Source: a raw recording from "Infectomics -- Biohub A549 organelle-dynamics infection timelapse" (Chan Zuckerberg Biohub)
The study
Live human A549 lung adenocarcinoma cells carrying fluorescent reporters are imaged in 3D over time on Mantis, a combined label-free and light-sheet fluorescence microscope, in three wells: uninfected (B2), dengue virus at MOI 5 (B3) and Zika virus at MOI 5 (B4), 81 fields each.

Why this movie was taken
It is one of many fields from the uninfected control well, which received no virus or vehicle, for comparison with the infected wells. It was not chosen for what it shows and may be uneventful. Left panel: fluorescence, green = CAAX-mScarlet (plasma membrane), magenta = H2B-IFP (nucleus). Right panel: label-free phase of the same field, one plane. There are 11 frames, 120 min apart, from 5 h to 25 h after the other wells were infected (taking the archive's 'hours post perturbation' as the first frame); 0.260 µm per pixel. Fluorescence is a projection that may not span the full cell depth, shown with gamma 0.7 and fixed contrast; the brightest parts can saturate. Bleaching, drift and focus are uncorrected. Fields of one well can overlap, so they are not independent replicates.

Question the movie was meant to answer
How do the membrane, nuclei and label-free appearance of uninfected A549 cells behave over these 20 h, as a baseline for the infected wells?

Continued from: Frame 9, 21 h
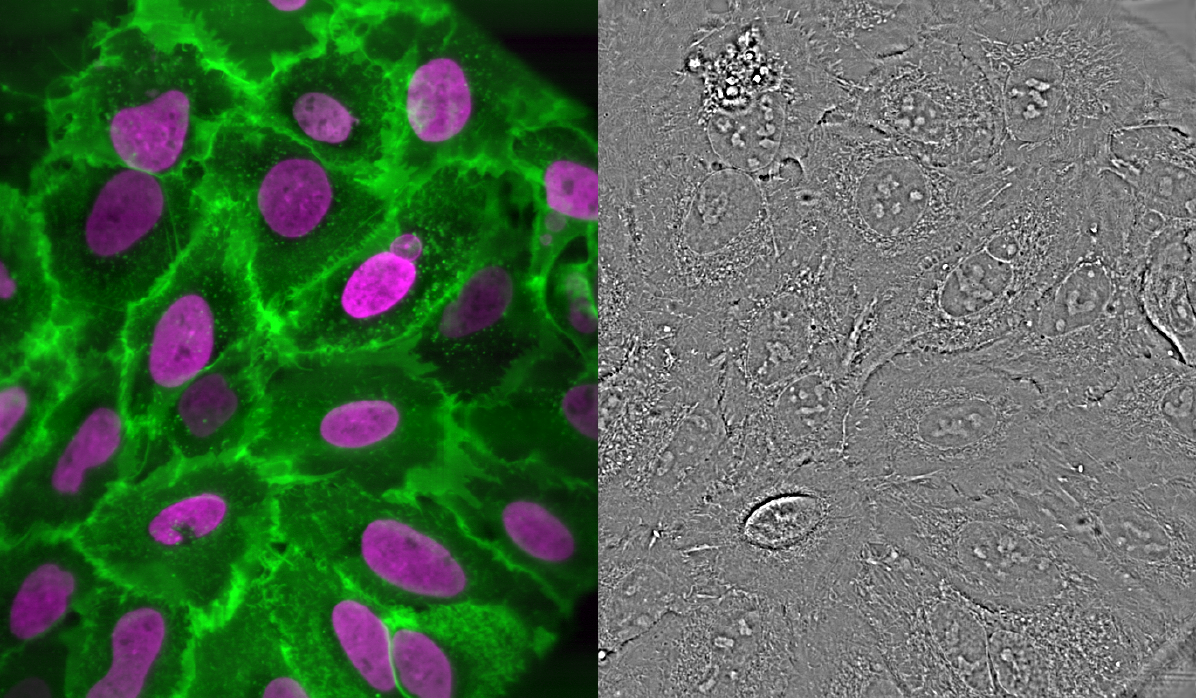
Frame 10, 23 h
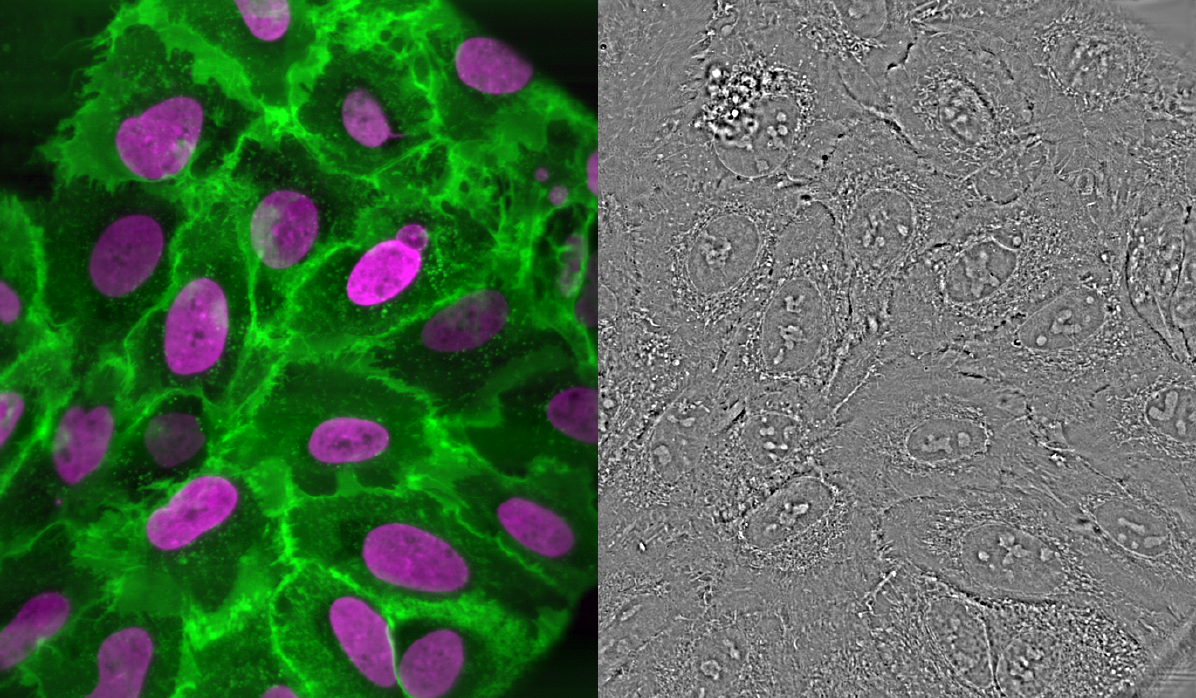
The cell with the refractile nucleus has relaxed without dividing. Its nucleus has re-expanded by about half in projected area, the stark phase outline is gone, and only a notch remains where H2B was hollowed. Local thickening with reversible indentation, probably by vesicles or cytoskeletal load, therefore fits better than mitotic entry.

The curled nub of the presumed bridge is drawn out again into an H2B tail of about 9 µm. Its chromatin stub is therefore still extensible and probably still caught by the cytoskeleton or membrane, so migration can stretch it even without a visible partner. Near the right edge, two round H2B bodies that sat beside a nucleus now lie about 10 µm from it; they are probably micronuclei, which moved separately from that nucleus as it withdrew. Several such bodies already flanked it in earlier frames, so they are another long-standing chromatin defect needing no virus.

A neighbour's lamella now covers half of one central nucleus, so overlaps keep forming. The budded nucleus keeps its bud, while CAAX puncta gather beside it again, so their distribution fluctuates. The granule-filled cell keeps an intact nucleus with its granules clustered.

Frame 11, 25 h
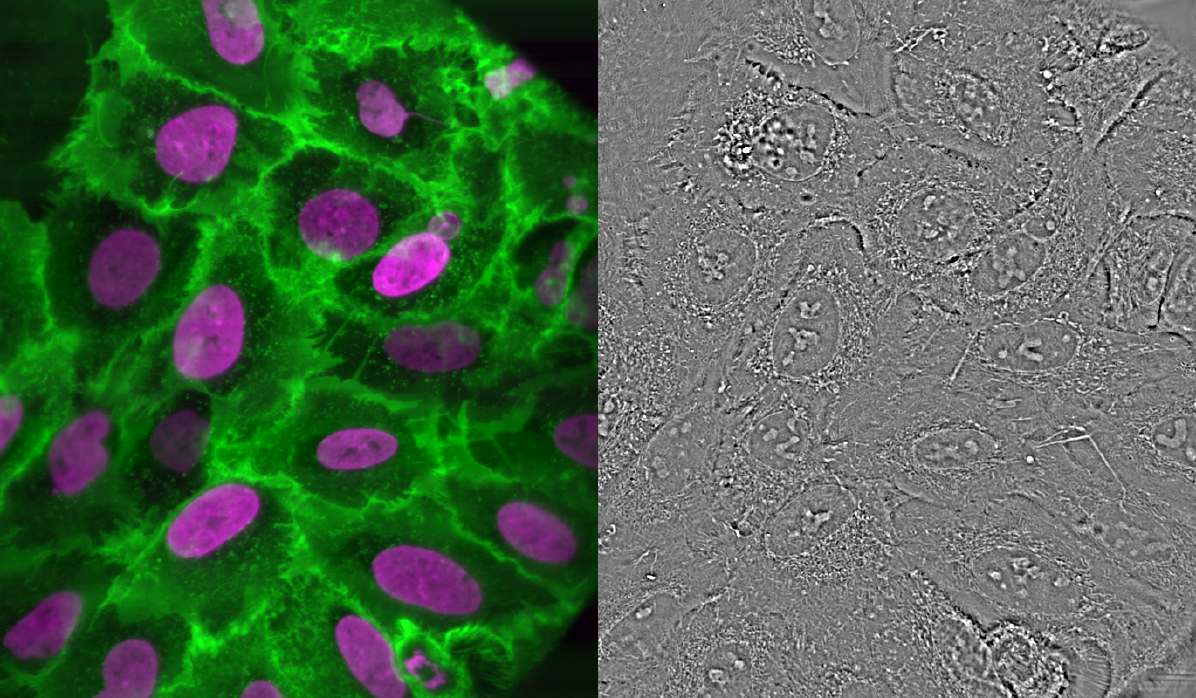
A cell at the lower edge has probably entered mitosis. Its smooth interphase nucleus has given way to a compact H2B ring with a hollow centre, its body is thick and strongly refractile, and CAAX-lined fibres fan out over its former footprint. The ring fits prometaphase chromosomes arranged around a spindle seen end-on, although a dying cell with condensed chromatin remains possible, and no later frame can settle it. At the upper right edge, another cell is probably in mitosis too: it has thickened, and its oval nucleus of about 250 µm² has become a blocky H2B bar of about 105 µm², close to the size of the plate seen at 7 h. It lies at the limit of the lit field, so contraction or partial imaging remains possible.

The H2B tail has lengthened again to about 16 µm while its nucleus has become waisted, supporting renewed pulling on the stub of an old bridge. The budded nucleus keeps its bud as a neighbour's nucleus draws close, and the granule-filled cell keeps an intact nucleus. Over 20 h, uninfected cells therefore show rounding, nuclear defects and vesicle clusters, so none alone indicates infection.

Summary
Uninfected A549 cells kept a living, motile sheet from 5 to 25 h, continually exchanging neighbours. CAAX-mScarlet showed ragged borders, overlapping lamellae and fibres left by retracting cells; a small gap that opened near slowly released adhesions by 19 h had sealed by 21 h. One cell was in mitosis at 7 h, with an H2B plate, and two flat presumed daughters lay there at 9 h. By 15 h, a cell rounded at 13 h and another dim-H2B cell had probably divided. A lower-left cell probably divided between 17 and 19 h, with summed H2B conserved, and compact H2B figures suggest two further mitoses at 25 h. Completed divisions are inferred across two-hour gaps. A chromatin bridge, probably from a division before the movie, stretched to about 40–50 µm at 9–15 h, shrank to a nub by 21 h and was drawn out again by 25 h. Nuclei bent and recovered, while one budded nucleus kept its bud throughout. A refractile body travelled with one cell from 11 to 15 h; granules filled that cell at 17 h and had clustered by 21 h, its nucleus still intact. No cell death was clearly seen.

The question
The movie answers partly. Membranes remodelled continually (5–25 h), most nuclei stayed in interphase with clear nucleoli, and phase showed granular perinuclear cytoplasm throughout. Rounding (7, 13, 25 h), vesicle or granule clusters (9, 17–25 h), deformed nuclei, micronuclei and a chromatin thread, and stark refractility (19–21 h) all occurred without virus, so none alone indicates infection. Median nuclear H2B fell by nearly 40% between 5 and 9 h and then changed little, as it did in another field of this well. The loss was uneven between cells, and the cause (bleaching, focus or reporter level) is not shown, so dimming is not evidence of chromatin loss. One field, with cells entering and leaving, cannot give rates of division, death or migration, and nothing here tests an infection effect.

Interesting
1. The budded nucleus kept a chromatin-poor bud with an H2B-rich rim for 20 h. A stable lamina-defective herniation or an attached micronucleus could explain it. Persistence is well supported; the cause is not. Lamin A/B1 staining, a nuclear-import reporter and cGAS would test envelope integrity, which matters because DNA sensing could alter the antiviral baseline.

2. Two nuclei that separated between 5 and 7 h were probably sisters joined by a chromatin bridge: an H2B thread reached at least 39 µm by 9 h, was kinked and about 50 µm long at 15 h, recoiled to about 2 µm by 21 h and re-extended to 16 µm by 25 h. In other cells, bridges last a median of about 10 h and break under actomyosin force (PMC7347108). I am confident of the thread and its length changes, moderately so of a break between 15 and 19 h, since thin stretches can leave the imaged depth. Full-depth imaging every few minutes with BAF labelling and actomyosin inhibition would test this.

3. The refractile body travelled with a cell, then apparently gave way to clustered granules, with specks in the H2B channel. Engulfment and breakdown of a dead-cell remnant are plausible, but the cell's own vacuolation or autofluorescence remains possible. Full-depth imaging with LAMP1, a pH-sensitive dye and labelled debris would test this.

